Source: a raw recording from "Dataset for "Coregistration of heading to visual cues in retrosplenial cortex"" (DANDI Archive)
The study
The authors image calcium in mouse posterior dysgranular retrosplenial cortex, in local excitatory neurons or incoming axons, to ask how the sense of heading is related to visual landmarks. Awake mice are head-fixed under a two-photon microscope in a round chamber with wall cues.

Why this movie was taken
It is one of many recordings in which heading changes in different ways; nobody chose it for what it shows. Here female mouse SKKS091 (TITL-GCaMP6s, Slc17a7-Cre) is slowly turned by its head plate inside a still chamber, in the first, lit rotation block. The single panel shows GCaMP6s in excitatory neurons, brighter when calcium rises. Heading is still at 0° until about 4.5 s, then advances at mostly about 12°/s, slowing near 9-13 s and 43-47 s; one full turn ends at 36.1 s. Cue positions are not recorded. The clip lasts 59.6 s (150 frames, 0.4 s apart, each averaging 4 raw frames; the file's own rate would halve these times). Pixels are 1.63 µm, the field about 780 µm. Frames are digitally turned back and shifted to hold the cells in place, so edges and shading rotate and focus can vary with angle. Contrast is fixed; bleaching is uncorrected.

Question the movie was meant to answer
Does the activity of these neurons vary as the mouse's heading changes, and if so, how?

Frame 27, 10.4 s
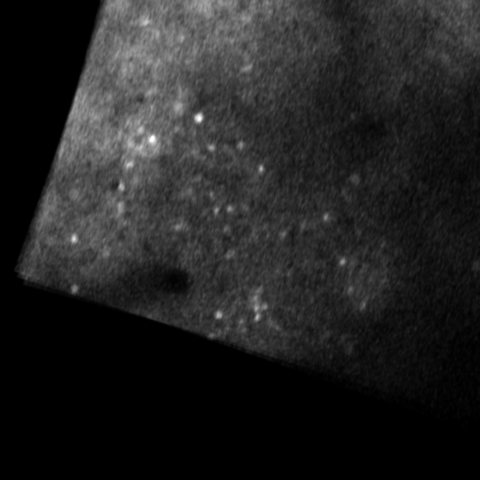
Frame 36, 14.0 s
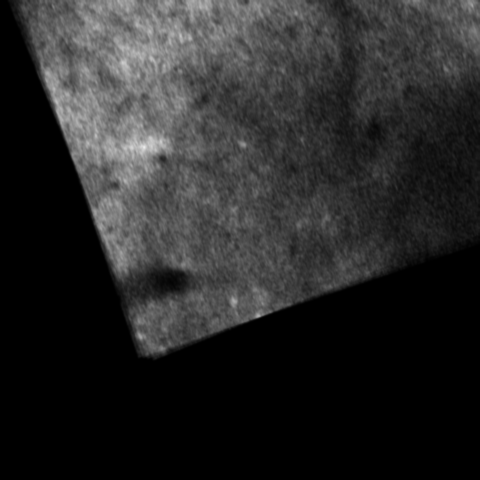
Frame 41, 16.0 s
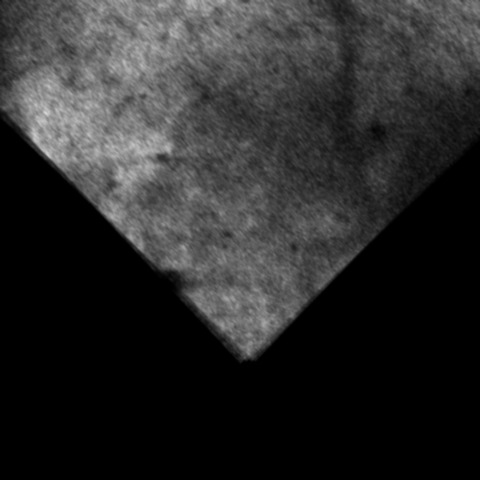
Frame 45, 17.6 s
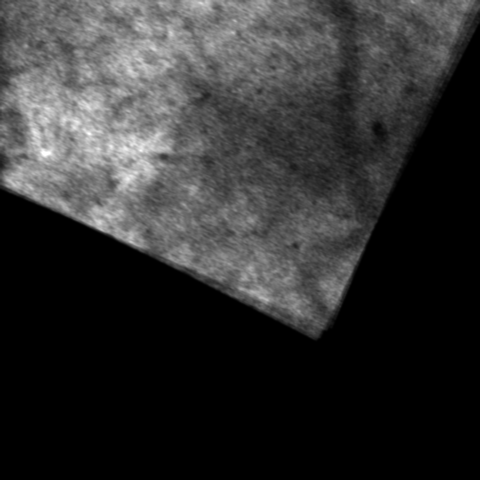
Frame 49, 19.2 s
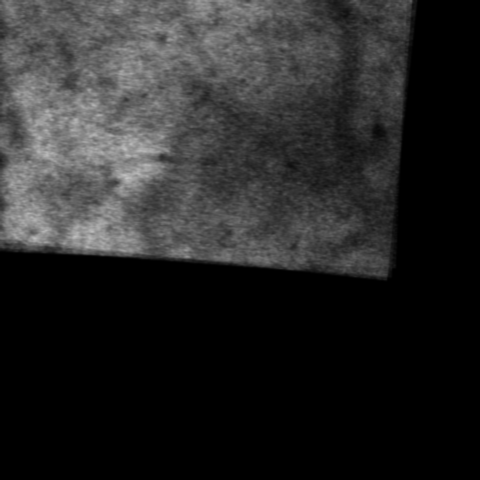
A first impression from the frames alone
Three neurons repeat their lap 1 signals at the same tissue rotation angle, not at the same recorded heading. Seen: the first soma of the sequential pair is bright at 10.4 s and again at about 39.6 s; the second at 11.2 s and about 40.4 s. From the slope of the field edge I estimate tissue rotation of about 72° and 73° for the first and about 81° and 83° for the second. Recorded headings are about 61° versus 44°, and about 65° versus 55°. The loose-group neuron also dims at roughly 70° or just beyond of tissue rotation on both laps. Near 9-13 s the tissue keeps turning while the recorded heading slows, but near 44-46 s both nearly stop. Inference: the heading record may have slipped once, early in lap 1. If so, plotting against it would smear or split real tuning curves. A focal plane that returns with angle would also align to tissue rotation, so this does not prove tuning.

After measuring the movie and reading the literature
Heading log lags real head rotation by 28°
In one of four head-rotation recordings opened, the logged heading of a slowly turned mouse fell about 28° behind the rotation visible in the images and stayed behind, and cells that switched at the same head angle on both laps did so mostly as a group, as a shift of the imaged depth would cause.

Two things come first. The cause of the heading offset is untested, because chamber coordinates and video were not available. And a test that could have shown cell-by-cell tuning mostly failed: swapping cell identities between laps left the agreement almost unchanged (p 0.90, 0.20 and 0.23; 0.035 in one window).

A mouse was turned by its head plate while retrosplenial neurons were imaged, so the picture itself records how far the head turned. Edge angle and log agree to about 1° until 8.8 s, part between 9 and 14 s, and differ by about 28° for the rest of the clip. Scan-line noise, independent of the edges, gives the same answer. At 45-47 s both stop together, so the log otherwise follows the head. This is 1 of 4 head-rotation movies; a second has a reversible lag of 6-7°.

Of the three neurons named by the first reader, two repeat clearly at the same rotation (70-74° on both laps) and not at the same logged heading (about 60° then 44-47°). The third matches loosely. Across 182 ROIs, 22 had clear steps on both laps, 15 of the same sign; 14 of those 15 repeat closer in rotation. With windows set in logged heading it is 12 of 14.

This is poor evidence for tuning. The background texture, with bright spots clipped, passes from one plane to another and follows rotation, not the log: four lap 1 frames match lap 2 within 2° of rotation but 6-26° of heading. Bright cells among 124 that stay in view fall from about 22 to 1 over the same range on both laps. A depth shift with head angle is the simplest reading, inferred without a depth stack. Real activity is mixed in: 7 of 22 cells step in opposite directions, and at early angles cells repeat poorly against either reference.

The offset does not prove a faulty log. The chamber floats and its angle is sensed; a mouse gripping the floor could carry it along. Gradual recovery and reversible wobbles in the log lean slightly this way. If the log failed, tuning from before the slip would be smeared against later laps; if the chamber moved, the log remains right for wall cues.

The passages of the paper I read report neither. Artefacts from depth motion are known from running mice (PMC7318612). The value is practical: compare de-rotation angle with logged heading, and check depth against angle, before fitting tuning. Best test: chamber coordinates, angles for all 2600 raw frames, and a depth stack.

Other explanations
A. Cause of the offset: the floating chamber was really carried about 28° with the mouse, so the log (relative to chamber) is right; about 50%, untested. For: the log slows and recovers gradually; it wobbles by about ±6° near 22-30 s without matching tissue motion, and 16005716 shows a reversible lag; two other logs are very smooth (residual sd 0.3-0.5°). Against: the chamber should have been stationary, and lap 2 shows no second slip.
B. Cause of the offset: a log or tracking error, as the first reader proposed; about 35%, untested. For: a single permanent step. Against: gradual recovery and reversible wobbles. The Methods passages read do not say how heading was logged in head rotation. Other causes: about 15%.
C. Meaning of the repeat: real direction tuning to true head angle; about 8% as the main cause. The test that could have supported it, cell identity shuffling, came out mostly against it (p 0.90, 0.20, 0.23; 0.035 in one window).
D. Curator's de-rotation as source of the offset: excluded by scan-line direction.
E. Cells aligned to logged heading: not supported (1 of 15, or 2 of 14 with heading windows).

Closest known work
Nearest opened: PMC7318612 (passages read). Same: axial motion mimics or hides activity in cortical two-photon imaging; correction changed apparent running dependence in 27% of 1321 synapses. Differs: driven by running, in boutons, with shifts of a few µm. PMC10082791 (passages read): same experiment and tuning analysis, no offset or depth change reported. PMC7906988 and PMC11192748 (passages read): floating chambers with tracking and place cells; nothing on slip in those passages. Abstracts only: PMC8823706 (angular-velocity cells), PMC10060160 and PMC10932540 (head-direction drift and re-anchoring). Voigts and Harnett 2020 and Hennestad 2021 are cited by the paper and were not opened. What is left as new: only the 28° offset in this file and the angle-locked plane change, both data-quality facts.

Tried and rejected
Whole-image spot matching gave no clear lag (lap 2 best frame stuck near 98 or 104). The first unwrapping failed for 16005716 (false 90° offset) and was redone against heading modulo 90°. The first Wilcoxon test (p = 1e-4) used windows that favour rotation and treats cells that switch together as independent, so I no longer rely on it; a check replaces it. The apparent jump after 58.5 s is the end of the printed heading list. PROCESSING: averaging 4 raw frames, de-rotation and shifts could blur angles by a few degrees but cannot make a lasting 28° step, since raw scan lines show it. The roughly 10 px lap-to-lap shift was corrected. Heading was interpolated from 1.5 s samples; this cannot create 28°. The excerpt holds under two laps, which limits every repeat test.

